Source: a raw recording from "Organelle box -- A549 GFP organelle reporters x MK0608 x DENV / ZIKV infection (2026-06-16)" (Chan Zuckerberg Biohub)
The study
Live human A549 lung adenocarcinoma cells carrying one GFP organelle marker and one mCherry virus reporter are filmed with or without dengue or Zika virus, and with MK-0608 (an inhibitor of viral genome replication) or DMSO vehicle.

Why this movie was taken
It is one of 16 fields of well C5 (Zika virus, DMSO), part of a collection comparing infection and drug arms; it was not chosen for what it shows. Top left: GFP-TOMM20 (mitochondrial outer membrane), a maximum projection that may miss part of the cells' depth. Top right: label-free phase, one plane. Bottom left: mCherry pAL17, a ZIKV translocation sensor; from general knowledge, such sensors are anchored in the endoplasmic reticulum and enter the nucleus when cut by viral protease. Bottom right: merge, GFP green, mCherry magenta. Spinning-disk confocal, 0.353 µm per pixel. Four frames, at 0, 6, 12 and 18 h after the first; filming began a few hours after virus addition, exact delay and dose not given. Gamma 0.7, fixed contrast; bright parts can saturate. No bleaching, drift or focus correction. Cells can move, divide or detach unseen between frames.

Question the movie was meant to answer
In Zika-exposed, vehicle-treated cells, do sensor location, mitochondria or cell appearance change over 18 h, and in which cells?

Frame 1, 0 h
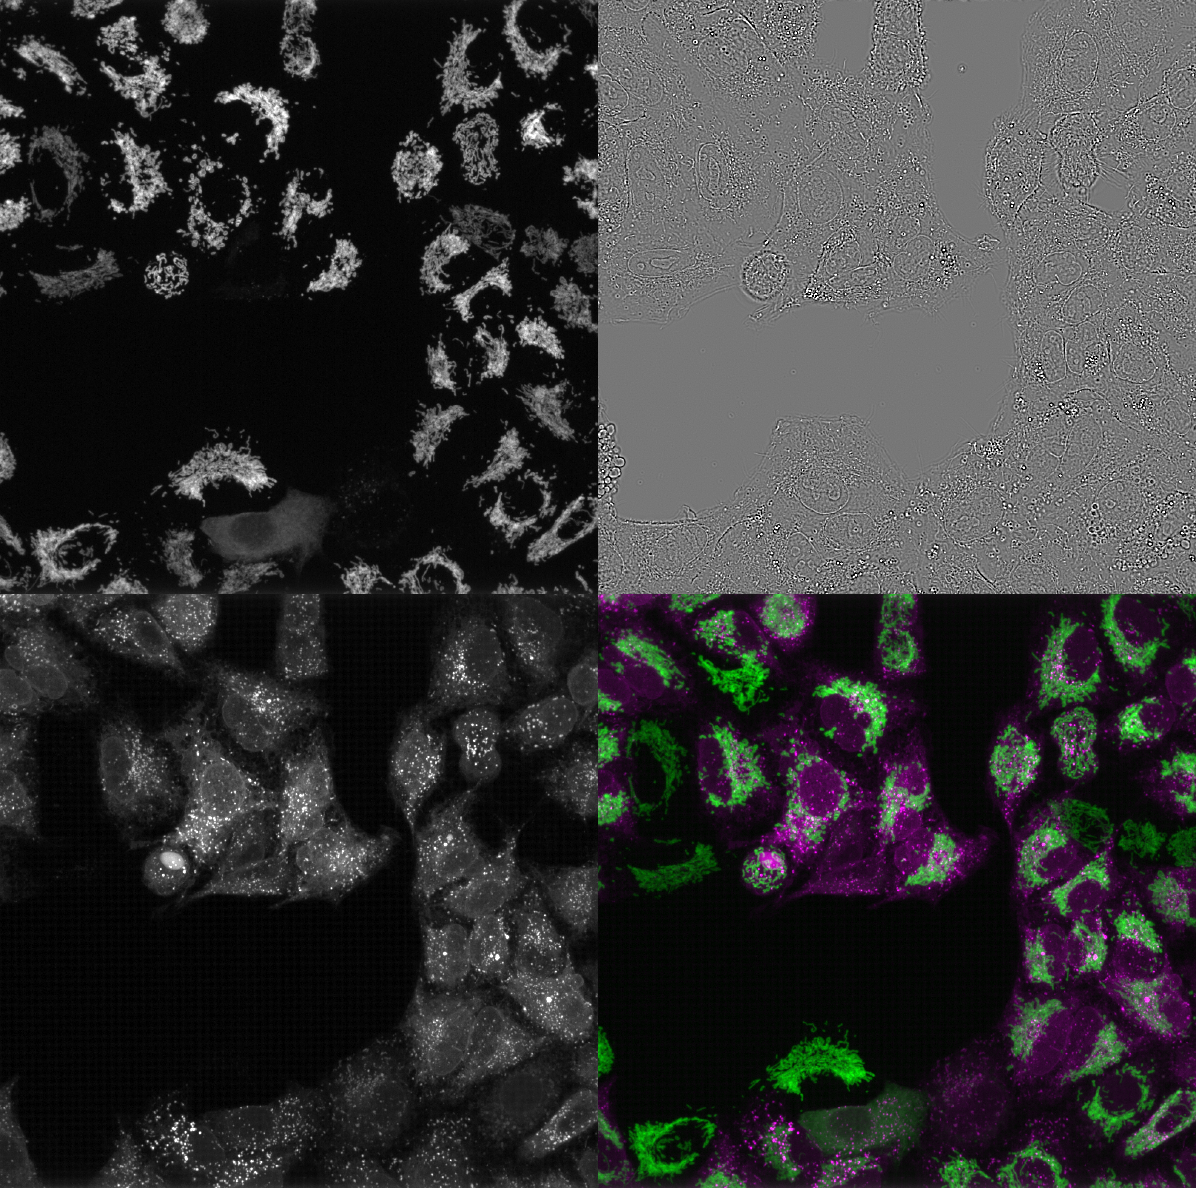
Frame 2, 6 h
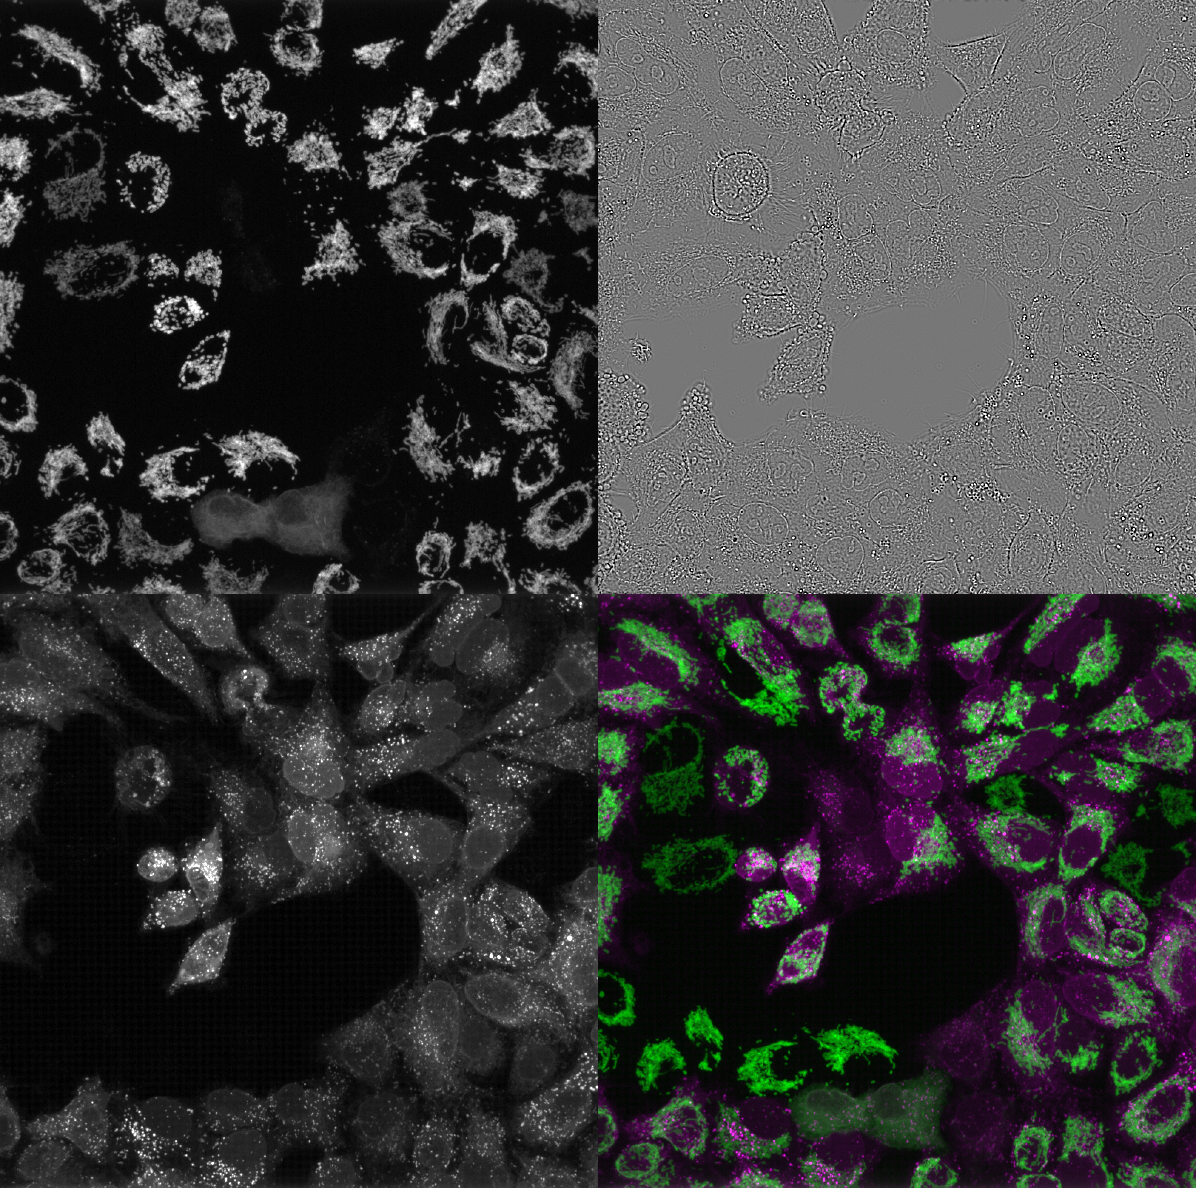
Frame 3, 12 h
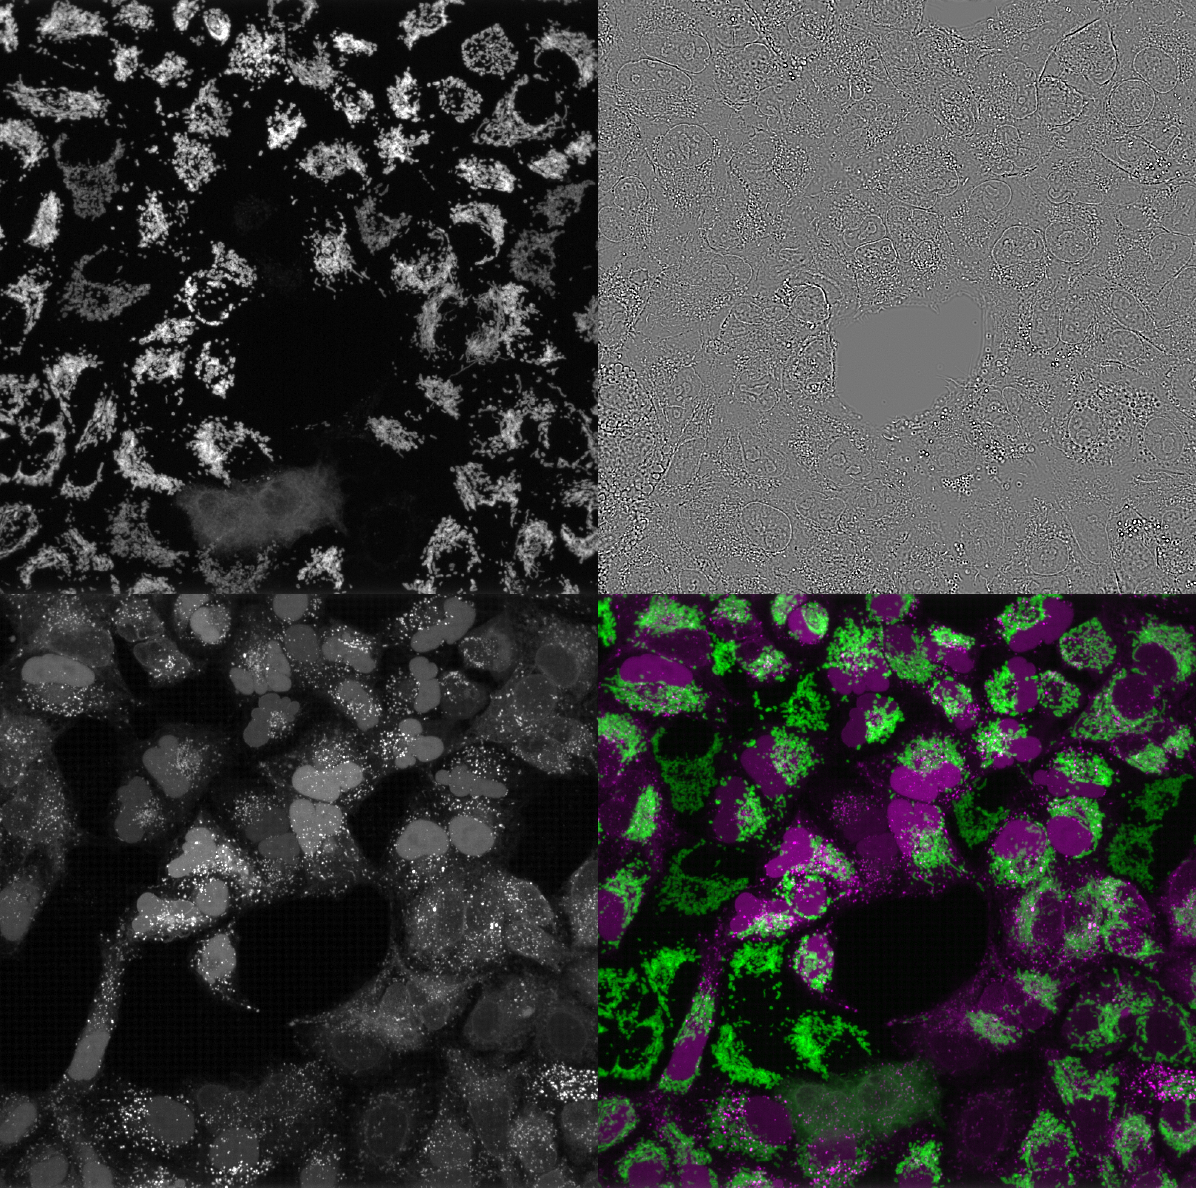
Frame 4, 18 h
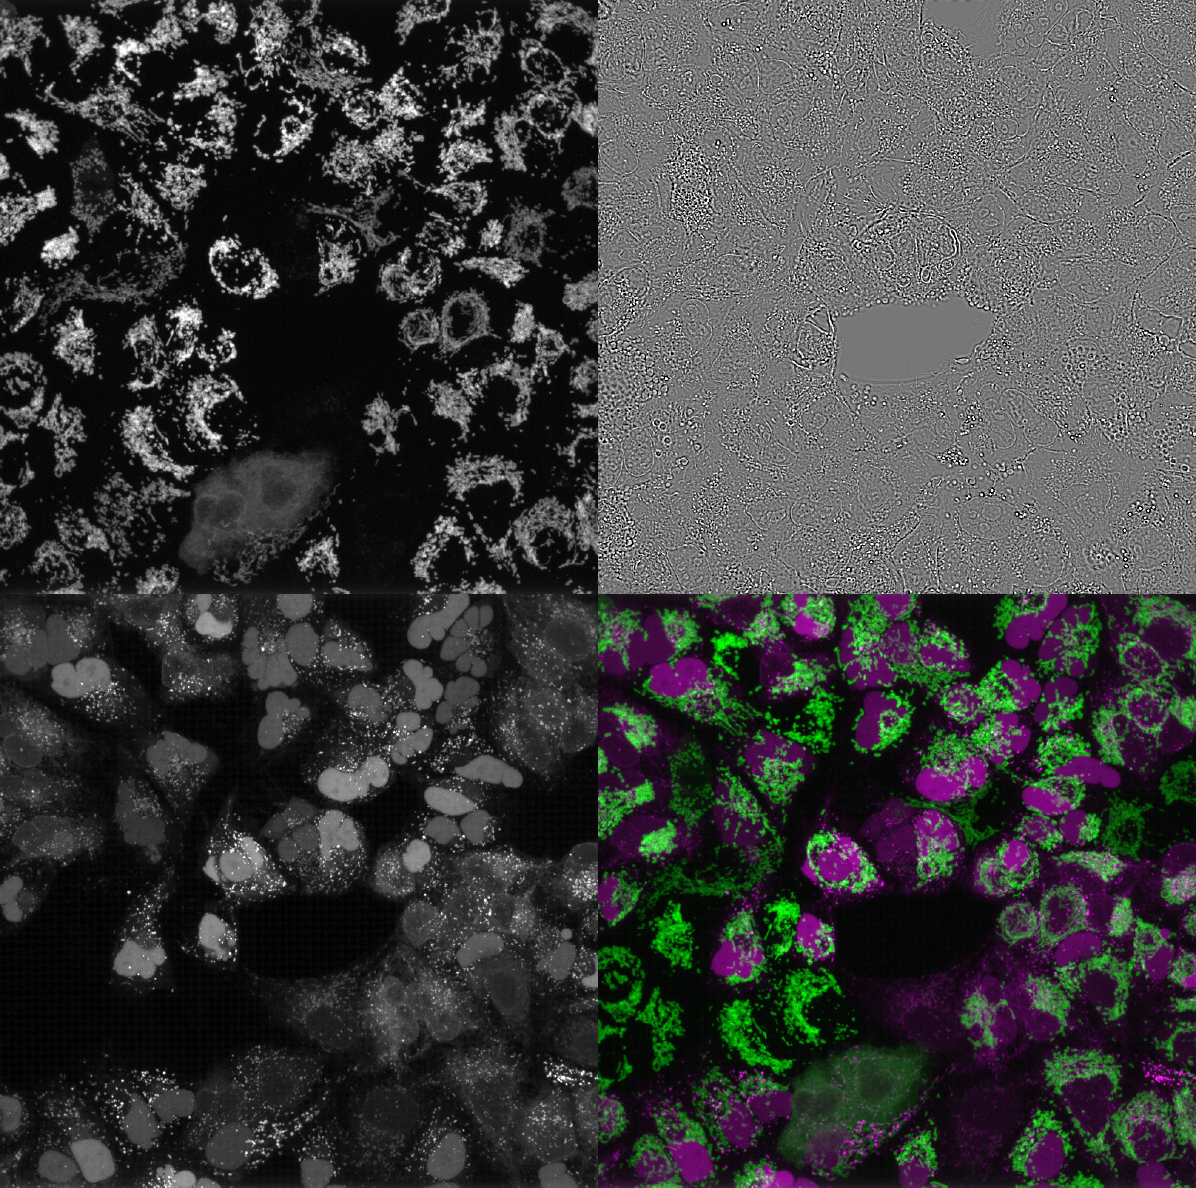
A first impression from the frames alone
Nuclei with activated sensor are lobed to nearly segmented, with mitochondria packed into the hollow. The frames show many mCherry-filled nuclei that are bean-shaped, bilobed or cluster-like at 12 and 18 h, with TOMM20 mitochondria seated in the indentation. From other work, a juxtanuclear Zika ER compartment can bend the nucleus. The near-segmented shapes at 18 h may go beyond a simple dent, which would suggest added force from a microtubule or centrosome-centred cage, lamina weakening, or multinucleation. Nuclear filling itself makes shape easier to see, and there is no DNA marker.

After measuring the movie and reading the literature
Lobed nuclei in Zika-sensor-positive cells, also without virus
In two Zika-exposed fields, about 24 of 78 nuclei that had filled with the infection sensor were divided into three or more lobes, two of them like flowers, but lobed nuclei also occur in uninfected cells, so it remains unproven that infection causes them.

The test that would settle this cannot be run: there is no DNA stain, and unfilled mock nuclei could not be segmented. Two tests that could be run went against a strong reading, so I claim less than the first reader.

What is seen: in the main field at 18 h about 14 of 36 sensor-filled nuclei have three or more lobes, and in C5_10 about 10 of 42. Two nuclei in the main field are flower-like: petals of similar brightness parted by clefts meeting at a juxtanuclear point. Median solidity at 18 h is 0.883 in the main field (19 of 31 below 0.90) and 0.929 in C5_10 (12 of 37).

What went against it: lobing does not measurably deepen. In 18 position-paired nuclei, 11 fall in solidity (p=0.39), and two other thresholds agree (p=0.93, 0.15). Mitochondria are enriched in the hollows only in the main field at 12 h (17 of 22, p=0.0005), not in the main field at 18 h (17 of 28, p=0.08), C5_10 (18 of 33, p=0.41) or D5_1 (19 of 28, p=0.51). Uninfected nuclei are lobed too: about 4-6 of 55 in DMSO and 3-5 of 50 in one of two MK-0608 fields. Lobed unfilled nuclei exist at 6 h, and one rosette sits in an unfilled cell of the drug-treated Zika field.

Filled Zika nuclei still appear more lobed than mock (24 of 78 v 4-6 of 55, p=0.001-0.011), but this vanishes if about 10 mock nuclei were lobed (p=0.11). Counts were unblinded, nuclei in a field are not independent, and the Zika + DMSO fields are one well.

Could the data handling do it? GFP is a maximum projection, so mitochondria above or below a nucleus can appear in its hollow or over its petals, which weakens the packing claim. The projection of the sensor channel is not stated; overlapping nuclei could mimic clusters, but do not easily give dark clefts. Gamma and fixed contrast change grey levels, not outlines at a strong edge. Only four frames, so division or fusion could be missed.

Best reading: an existing tendency of these cells, perhaps exaggerated by the known juxtanuclear Zika compartment, which bends nuclei into a bean shape in SNB19 cells (PMC8699624). Cause and force are untested. What remains new is only the flower outline in two cells. Next: blind scoring of DNA, lamin, pericentrin and dsRNA stains in mock and infected wells, and of the archive's virtual nucleus channel.

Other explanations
1. Baseline lobing revealed by sensor filling, about 35% as the full account. For: lobed nuclei in mock, at 6 h before filling, and in unfilled D5_1 cells; no significant change in solidity over 6 h. Against: 24 of 78 v 4-6 of 55, if mock was not undercounted about twofold.
2. Lamina or nuclear-pore weakening that lets ordinary force lobe the nucleus; possible contributor, about 25%. For: NS2B3 protease cleaves nucleoporins (PMC7354628, abstract only). Against: filled nuclei keep sharp edges and the sensor; lamina not labelled.
3. Multinucleation, micronuclei or overlapping cells; explains some, about 25% as a contributor. For: side-by-side ovals in the main field and D5_1, bodies of different brightness in a C5_10 cluster. Against, for the two flowers: similar petal brightness and one focus; a shared cytoplasm could also equalise brightness, so separate lobes are not excluded.
4. Early cell death, about 5%. Against: smooth filled lobes and filamentous mitochondria in the flowers.
5. Reporter expression or crowding could cause the mock lobing; untested.
6. Projection or display, see full report; about 10% for the hollow-mitochondria part, less for outlines.

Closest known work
PMC8699624 (nearest; opened, matched passages): Zika in SNB19 cells makes a toroidal, centrosome-centred viroplasm with a microtubule cage, and the nucleus is 'typically distorted into a concave bean-like shape' beside it. The Figure 1 caption and text suggest that the figure shows this. Same: dented nucleus facing a juxtanuclear zone. Different: fixed SNB19 cells, no live sensor. Left as new: only the many-lobed and flower outlines in A549, which are not in the passages read, and whose link to infection is unproven.
PMC13517270 (opened, matched passages): NS3 alone builds a centrosome- and Golgi-associated compartment at the nuclear edge; no lobing in passages read.
PMC8435300 (opened, matched passages): EM of Zika factories in glioblastoma; lobing not in the matches.
PMC9640912 (opened, term search with no match): protease-cleaved live dengue reporter.
PMC3447744 (abstract only): kidney-shaped nucleus round the cytomegalovirus assembly compartment.
PMC516025 (abstract only): cytoskeleton and nuclear lobulation in HL-60 cells.

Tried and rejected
Progressive lobing from 12 to 18 h: rejected as unsupported; my eight pairs were selected, and all 18 pairs give p=0.39, with no significance at other thresholds. Mitochondria filling hollows as a general rule: not upheld (1 of 4 frames). Lobing only after conversion: rejected (6 h nuclei). Automatic segmentation caught cytoplasm, so its numbers, mock included, are not used. Solidity of unfilled mock nuclei could not be measured; only by-eye unblinded counts. Some a check and 38 outlines are merged or cut, and pairing uses position only. A final literature search on lamin and microtubule-driven lobing was refused.

